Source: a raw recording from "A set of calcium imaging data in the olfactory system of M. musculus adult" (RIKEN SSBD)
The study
In vivo two-photon GCaMP imaging of sensory neuron cell bodies, their axon terminals in olfactory bulb glomeruli, and mitral/tufted cells. The collection was made to compare activity during nasal airflow (natural breathing, artificial sniffing or continuous flow) and during odors at several dilutions.

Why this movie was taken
It is one of many trials, not chosen for what it shows. A living, tracheotomized mouse expresses GCaMP3 (brighter when calcium rises) in mitral/tufted cells; that these are dendrites in glomeruli is inferred. Odor: acetophenone 1:100 (inferred from the file label), for 12 s. Artificial sniffing, one cycle per 0.6 s (inferred). Stimulus times are not recorded; onset at about 55 s is inferred from other trials of the series, and no sniff trace is supplied. Both panels show the same 282 x 24 µm strip, 0.66 µm per pixel. Top: fluorescence, fixed contrast, lightly smoothed. Bottom: blurred dF/F against the 48-53 s mean: black no change, red +30%, yellow +80%, white +150% or more, blue -25%, cyan -50%. 292 frames, 0.096 s apart, each the mean of 3 scans, cover 48.0-75.9 s of an 81 s recording. Motion and bleaching are uncorrected.

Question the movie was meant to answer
Does fluorescence in the strip change around the odor period or with the sniff cycle, and if so when, where and in which direction?

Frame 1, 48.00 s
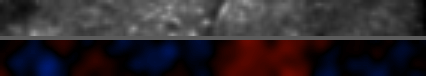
Mitral and tufted cells are the output neurons of the olfactory bulb, and this strip probably crosses their apical dendritic tufts in several neighbouring glomeruli. Each glomerulus collects axons from sensory neurons sharing one odorant receptor. Those axons release glutamate onto the tufts, while periglomerular and short-axon cells inhibit both the terminals and the tufts. Calcium enters through voltage-gated channels and NMDA receptors, so GCaMP3 brightness follows dendritic excitation, smoothed over a few hundred milliseconds. Because the trachea is cut, the pump, not breathing, draws air through the nose, about every 0.6 s. Airflow alone can drive these cells, since many sensory neurons are also mechanosensitive. Acetophenone should then show which glomeruli are excited, suppressed or unaffected.

The tissue is now in its pre-odor state, about 7 s before the inferred onset. GCaMP3 labels a fine, mottled neuropil, brightest in small profiles beside a narrow dark cleft that may be a glomerular border or a vessel. Calcium signal is modestly above its baseline mean in one broad domain beyond that cleft, roughly 60 µm wide, and at or slightly below it elsewhere. That domain may be one glomerulus caught in a sniff-driven or spontaneous rise, but one frame cannot exclude noise or tissue movement.

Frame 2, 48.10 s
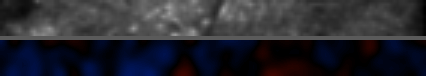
The tufts remain in their pre-odor state, and nothing here amounts to a clear response. The domain beyond the cleft loses most of its elevated signal within one 0.096 s frame, from about 9% above baseline to nearly none, while much of the remaining neuropil sits slightly below it. The fall is quick but small. In beating heart cells GCaMP3 dims with a decay time of about 220 ms [PMC4630588], so a few percent could be lost in one frame at the end of a calcium transient, and frame noise could supply the rest. The drop therefore does not count against a sniff-driven or spontaneous glomerular rise.

Tissue movement is not needed to explain it: the cleft looks a little longer and clearer, but the small bright profiles around it shift by less than half a micrometre. Heartbeat and the animal's own breathing through the tracheotomy could still move the bulb slightly in depth. Sniff coupling would require a rise that recurs about every 0.6 s, which two frames cannot test.

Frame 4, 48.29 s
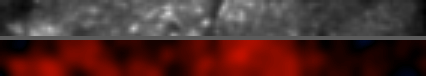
Mitral and tufted dendrites across much of the strip now appear to be taking up calcium together, still well before the inferred odor onset. GCaMP3 signal climbs over two successive frames, first by about 5% almost everywhere, then to nearly 20% above baseline in the roughly 55 µm domain beyond the cleft, with a focus near 25%, and to about 10% in tufts toward the opposite end. Tissue past that domain stays near baseline, an abrupt edge that suggests one glomerulus whose tufts share a common input.

The cleft and small bright profiles hold their positions while brightening, so a calcium rise fits better than lateral movement, although an axial shift remains possible. The pump's airflow is a probable driver, through mechanosensitive sensory axons releasing glutamate. The first elevation in this same domain may have been the tail of a previous sniff response. A repeat near 48.9 s would support sniff coupling.

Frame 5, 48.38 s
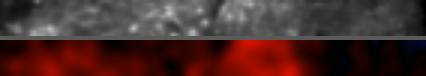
The tufts in the domain beyond the cleft are holding their calcium while most other dendrites hold or lose only a little of theirs, so the shared rise is just past its crest. GCaMP3 signal in the domain stays near 20% above baseline, with foci close to 30%, and has spread more evenly over about 50 µm, probably one glomerulus. Tufts at the opposite end keep about 10%, and those just before the cleft slip from about 13% to 9%.

This contrast suggests that the glomerulus receives stronger or longer-lasting sensory input, probably from airflow, or that periglomerular and short-axon cells curb its neighbours more. The losses elsewhere are only a few percent in 0.1 s, slow enough for calcium clearance, so they need no axial shift. The profiles hold their places while this one domain stays bright, which favours real dendritic calcium there.

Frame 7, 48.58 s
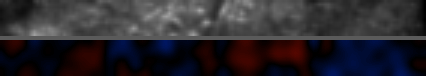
Mitral and tufted dendrites in the bright domain are probably clearing calcium as their brief excitation ends, returning the tissue close to its pre-odor resting state. GCaMP3 signal there drops from about 20% above baseline to 12% in one frame, then to about 4%, with weak patches left. Tufts toward the opposite end follow to around baseline, while tissue past the domain dips slightly below it.

The least responsive tissue, past the domain, dims by about 5%, so a shared axial shift or noise could supply part of the loss, but no more than about a third of the domain's. Calcium removal by pumps and exchangers is the better candidate for the rest. The profiles stay within about half a micrometre of their places, so sideways movement explains little.

This fall comes roughly 0.5 s after the first one, loosely compatible with the inferred 0.6 s sniff cycle, but one repeat cannot establish coupling.

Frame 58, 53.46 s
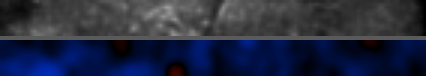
Mitral and tufted dendrites keep pulsing with the pump before any odor, while the domain beyond the cleft has settled to a lower level. On the near side of the cleft, GCaMP3 has risen and fallen by roughly 5-10% every 0.6 s since the last rise described. In this cycle it goes from about 7% below baseline to just above it, then back. The domain makes a smaller, later recovery, from about 10% to 4% below baseline, then slips again. It skipped the cycle near 48.9 s, when near-side tufts rose about 10%, so its coupling is less regular.

The steady period favours airflow-driven glutamate release; in other work, airflow evoked responses in about half of glomeruli, to varying degrees [PMC13116878]. The domain's lower level, after nearly 20% at its earlier height, could mean that spontaneous excitation ended or airflow input adapted. Bleaching alone should not spare the neighbouring tufts, but a slow focal shift remains possible. With no odor yet inferred, this low level need not mean active inhibition.

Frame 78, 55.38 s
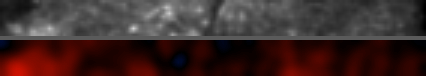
Mitral and tufted dendrites are fluctuating around rest as the inferred odor onset passes, with no clear acetophenone response yet. In the domain beyond the cleft, GCaMP3 dips about 14% below baseline across 60 µm, recovers to about 6% above it within 0.3 s, then sinks again, to only about 5% below, some 0.6 s after the first dip. This is the sniff period, riding on a level that has fallen by 7-8% over the last few seconds. Its sharp edges still suggest one glomerulus. The high activity at the start raises the baseline by only a percent or so, so the lower level is a real decline, either less drive or a slow focal shift.

Tufts past that domain, which had barely changed before, hold a rise of up to 10% for about 0.4 s while the rest of the strip falls, so they may form a separate glomerulus with its own input. Finally, nearly the whole strip brightens in one frame, by 4-13%, with a focus near 25% at the opposite end. A new sniff is due now, and acetophenone-driven calcium entry could begin this way, but an axial shift or noise could too; only a sustained rise would favor odor.

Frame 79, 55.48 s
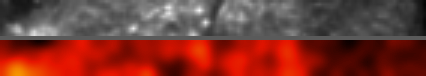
Mitral and tufted dendrites in most of the strip are now taking up calcium together, probably the start of the acetophenone response. The faint rise of the previous frame has grown rather than reversed. GCaMP3 averages about 25% above baseline from the opposite end through the central tufts to the domain beyond the cleft, with a focus near 60% at the opposite end, higher than in any pre-odor frame described so far. Tufts past that domain gain about 10%, with the same sharp boundary, so neighbouring glomeruli probably differ in input strength.

The bright profiles and cleft keep their places, and the unlabelled corner at the opposite end stays near baseline, which favours calcium over the axial shift or noise I raised last time. The rise begins when the next sniff is due. The likely source is sensory axons releasing glutamate, which depolarizes the tufts and opens NMDA receptors and calcium channels. At 1:100, many receptor types could be recruited. A strong airflow-driven sniff remains possible until the rise proves lasting.

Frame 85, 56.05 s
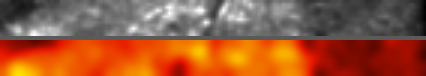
Mitral and tufted dendrites are now responding in sniff-timed pulses on a raised calcium floor, which makes acetophenone the likelier driver, although no odor trigger or sniff trace confirms it. GCaMP3 climbs to about 60% above baseline in the domain beyond the cleft within 0.2 s, with foci near 80%, falls to roughly 40% over the next 0.3 s, then rises again almost everywhere on the near side of the sharp boundary. The two rises begin about 0.6 s apart, matching the pump cycle, and calcium stays elevated between them, probably because each sniff's glutamate input arrives before the tufts clear the last load.

Tufts past the boundary peak about 0.1 s later, near 25-30%, and are still declining as the others rise again. They do respond, perhaps as a glomerulus with weaker, slower input or stronger inhibition. This lag, with the profiles holding their places, argues against one shared axial shift. A focus at the opposite end, now near 80%, exceeds its first peak, so its response may still be building.

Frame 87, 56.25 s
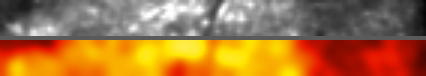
Mitral and tufted dendrites on both sides of the cleft are taking up a second large calcium load, probably from the next odor-laden sniff arriving before the first load was cleared. GCaMP3 rises from roughly 45-55% to about 65% above baseline in most of this region within 0.1 s, then nearly levels off around 70%. Tufts just before the cleft reach about 100% in places, above the domain's first peak. Summation on the raised floor or increasing odor at the epithelium could explain this, and both favor acetophenone over airflow alone.

The focus at the opposite end holds near 80%, then slips slightly, so there is little sign that its response is still building. Tufts past the sharp boundary again lag: as the others level off, a patch about 20 µm wide climbs to about 30%. This second delay supports weaker or slower input there, although noise is comparable to so small a rise. The tissue flanking the cleft now rises together, but before odor its two sides often pulsed out of step, with the change exactly at the cleft. The cleft is therefore probably a border between glomeruli, whether or not a vessel runs in it.

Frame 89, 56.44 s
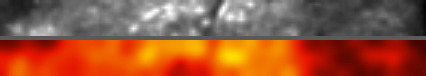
Mitral and tufted dendrites are probably clearing calcium between odor-laden sniffs, as glutamate input pauses while pumps and exchangers remove the second load. GCaMP3 falls steadily over 0.2 s, but unevenly across the cleft. Near-side tufts, including those just before the cleft, lose about a third of their signal, from roughly 60-70% to 40-50% above baseline, whereas the domain beyond it loses about a fifth and keeps about 55%, with a focus near 80%. Dendrites in the domain may still be receiving input, or may hold a larger load that takes longer to clear.

The domain remains above its previous trough of about 40%, which supports summation on a rising calcium floor, although the decline may not be over. The profiles keep their places, so sideways movement explains little, but some shared axial shift is possible.

Tufts past the sharp boundary fade in the same frames as the rest, so the second delay I described there was at most one frame and is weak evidence for slower input. A new rise near 56.6 s would strengthen sniff coupling.

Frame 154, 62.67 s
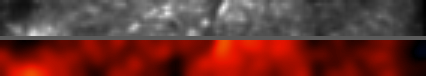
Mitral and tufted dendrites have settled into a much weaker, uneven response about 7 s after the inferred onset, after a peak that lasted unequally across the cleft. Near-side tufts crested at about 65-80% above baseline near 56.8 s and had lost half of this by about 59 s. The domain beyond the cleft kept cresting near 80% until 58.6 s, while its troughs climbed from about 40% to 55%, so summation on a rising calcium floor lasted about 3 s there; it reached half only by about 62 s. Near-side tufts now swing from roughly 15-20% down to about baseline and back within one 0.6 s sniff period. The domain stays elevated throughout, at roughly 20-35%, and crests and bottoms out about 0.1 s later.

Sensory neurons probably desensitize; in other mice, habituation of glomerular responses was traced to the sensory periphery [PMC4585128]. Periglomerular and short-axon cells may also curb glutamate release. The domain's receptor type may adapt less. Bleaching or slow focal drift could contribute, but the staggered timing and steady profiles argue against one shared shift. Tufts past the sharp boundary are only about 10% above baseline.

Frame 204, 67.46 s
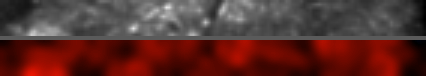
Mitral and tufted dendrites still pulse near the inferred end of the acetophenone pulse (about 67 s), on a calcium floor that is now thin and variable. In the domain beyond the cleft, GCaMP3 rises from about 12% above baseline to 36%, much the same crest as about 5 s earlier, then returns to about 13% in 0.4 s. Its troughs were about 20% near 62 s, 11-12% near 64 s and above 20% again near 66 s, so this deep fall alone does not mark odor leaving the epithelium. Fluctuating odor drive or glomerular inhibition could vary the floor; one cycle cannot separate these.

Tufts on the near side crest lower, near 10%, and approach baseline about 0.1 s before the domain bottoms out, then recover while it stays low. This preserved lag still argues against one shared axial shift.

Tufts past the sharp boundary now keep a modest 15-20% elevation through the cycle, more than the roughly 10% of a few seconds ago. Slower input or clearance could sustain it, but focal drift could too. Airflow may now drive much of the remaining rhythm.

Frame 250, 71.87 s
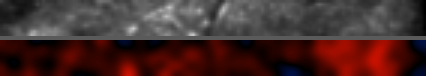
Mitral and tufted dendrites in most of the strip have returned to near rest about 5 s after the inferred odor offset, probably because acetophenone has cleared and adaptation or inhibition still limits airflow responses. The domain beyond the cleft made its last large odor pulse near 67.0 s and reached baseline by 67.9 s, about 12.5 s after the response began; its raised calcium floor is gone, apart from one isolated rise near 69.5 s. A small rhythm remains, compatible with airflow-driven sniffing: near-side tufts fall to about baseline and the domain to about 5% below it, then both recover to roughly 10% above it within 0.2 s. In this cycle they bottom and crest in the same frames, but the domain's usual lag is only about one frame, so one cycle does not show that it has changed.

Tufts past the sharp boundary do the opposite: across about 60 µm they rose as their neighbours fell, reached about 25% near 69 s, and still hold 10-15%, with no dip while the others dip. This is probably a separate glomerulus with a post-odor response, perhaps after release from inhibition. Such off responses, in glomeruli other than those excited during odor, are known from mitral and tufted dendrites in mice [PMC13066794]. Slow focal drift could also sustain it, though the sharp edges and dips elsewhere argue against a uniform shift.

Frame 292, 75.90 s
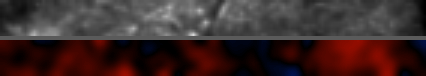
Mitral and tufted dendrites on both sides of the cleft have returned to a small rhythm around rest about 9 s after the inferred odor offset. Near-side tufts fall from roughly 5-10% above baseline to 3-4% below it over 0.4 s, then recover within 0.2 s. This matches the pump cycle and resembles the pre-odor rhythm in size, so airflow-driven glutamate release probably persists without acetophenone. The profiles dim and brighten in place, though axial motion locked to the cycle is not excluded. The domain beyond the cleft again recovers about 0.1 s later, as it usually did before and during odor, after a smaller rise, so a glomerulus-specific delay is likelier than an after-effect of the odor.

Tufts past the sharp boundary stay about 8-13% above baseline throughout, dipping only slightly, after swinging between about 6% and 24% over the last 4 s. Their elevation began before the inferred offset but grew once their neighbours' response ended. A post-odor response through release from inhibition therefore remains plausible, alongside slow calcium, persistent firing or focal drift; this trial alone cannot separate them.

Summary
Mitral and tufted dendrites collect glutamate from sensory axons in glomeruli, and GCaMP3 reports the calcium that follows. Before 55 s, the dendrites pulsed around rest every 0.60 s, by about 5% either way, probably driven by airflow; the domain beyond the cleft did so less regularly and about 0.1 s late. At about 55.4-55.5 s calcium rose across most of the strip. Near-side tufts crested at about 65-80% above baseline near 56.8 s and lost half by about 59 s. The domain built a rising calcium floor, crested near 80% until 58.6 s and reached half only by about 62 s. The decline is probably sensory adaptation and glomerular inhibition. Pulses continued until about 67 s, when the domain fell to baseline within roughly a second, and a small rhythm around rest remained to 75.9 s. Tufts past the sharp boundary responded weakly (crest about 30%), then rose again, to about 25% near 69 s, as their neighbours stopped. Neighbouring glomeruli therefore probably differ in input, adaptation and inhibition.

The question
Largely answered for timing and direction, not for cause. Fluorescence rises around the inferred odor period: it is near baseline at 48.58 s, broadly up at 55.48 s, weaker but still raised at 62.67 s and mostly near rest at 75.90 s. The rise lasts about 12 s, matching the odor duration, and three repeat trials of the same field show the same course, which makes acetophenone the probable cause. I saw no clear odor-evoked suppression; the small dips below baseline also occur before odor. Pulses 0.60 s apart ride on the response and occur before and after it in all four trials, so sniff coupling is very likely. Lateral movement stays below about 1 µm, and one rigid shift cannot explain domains that pulse out of step. Without odor or sniff records or a blank-odor trial, axial movement locked to the stimulus is not fully excluded.

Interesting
1. Dendrites on the two sides of the cleft adapt at different rates: the near side loses half its response by about 59 s, the domain only by about 62 s, and the repeat trials keep this order. Receptor types that desensitize differently, or different glomerular inhibition, could explain this. I am fairly sure of the difference, but not of its cause or of a slight recovery of the domain near 65-66 s. Imaging sensory terminals in the same glomeruli, with and without GABA-B block, would separate sensory from bulbar causes.

2. Tufts past the sharp boundary are raised more after odor (about 15%) than late in it (about 10%), and all four trials show this step with the same edge. An off response, known from mitral and tufted dendrites in mice [PMC13066794], perhaps through release from inhibition, fits well. Confidence is moderate, because a shift of well under a micrometre also recurs around offset. A calcium-independent reference fluorophore, receptor-tagged glomeruli and blank-odor trials would test it.

3. The domain beyond the cleft pulses about 0.05-0.1 s after the near side, before, during and after odor, in most cycles and in the repeat trials. In other work, response onset is set by the glomerulus within a window of about 150 ms [PMC6397951], so receptor-specific input timing is a likely cause. Confidence is fair that a lag exists but low on its exact size, which is under one frame. Faster line scans aligned to a recorded sniff trace would test it.

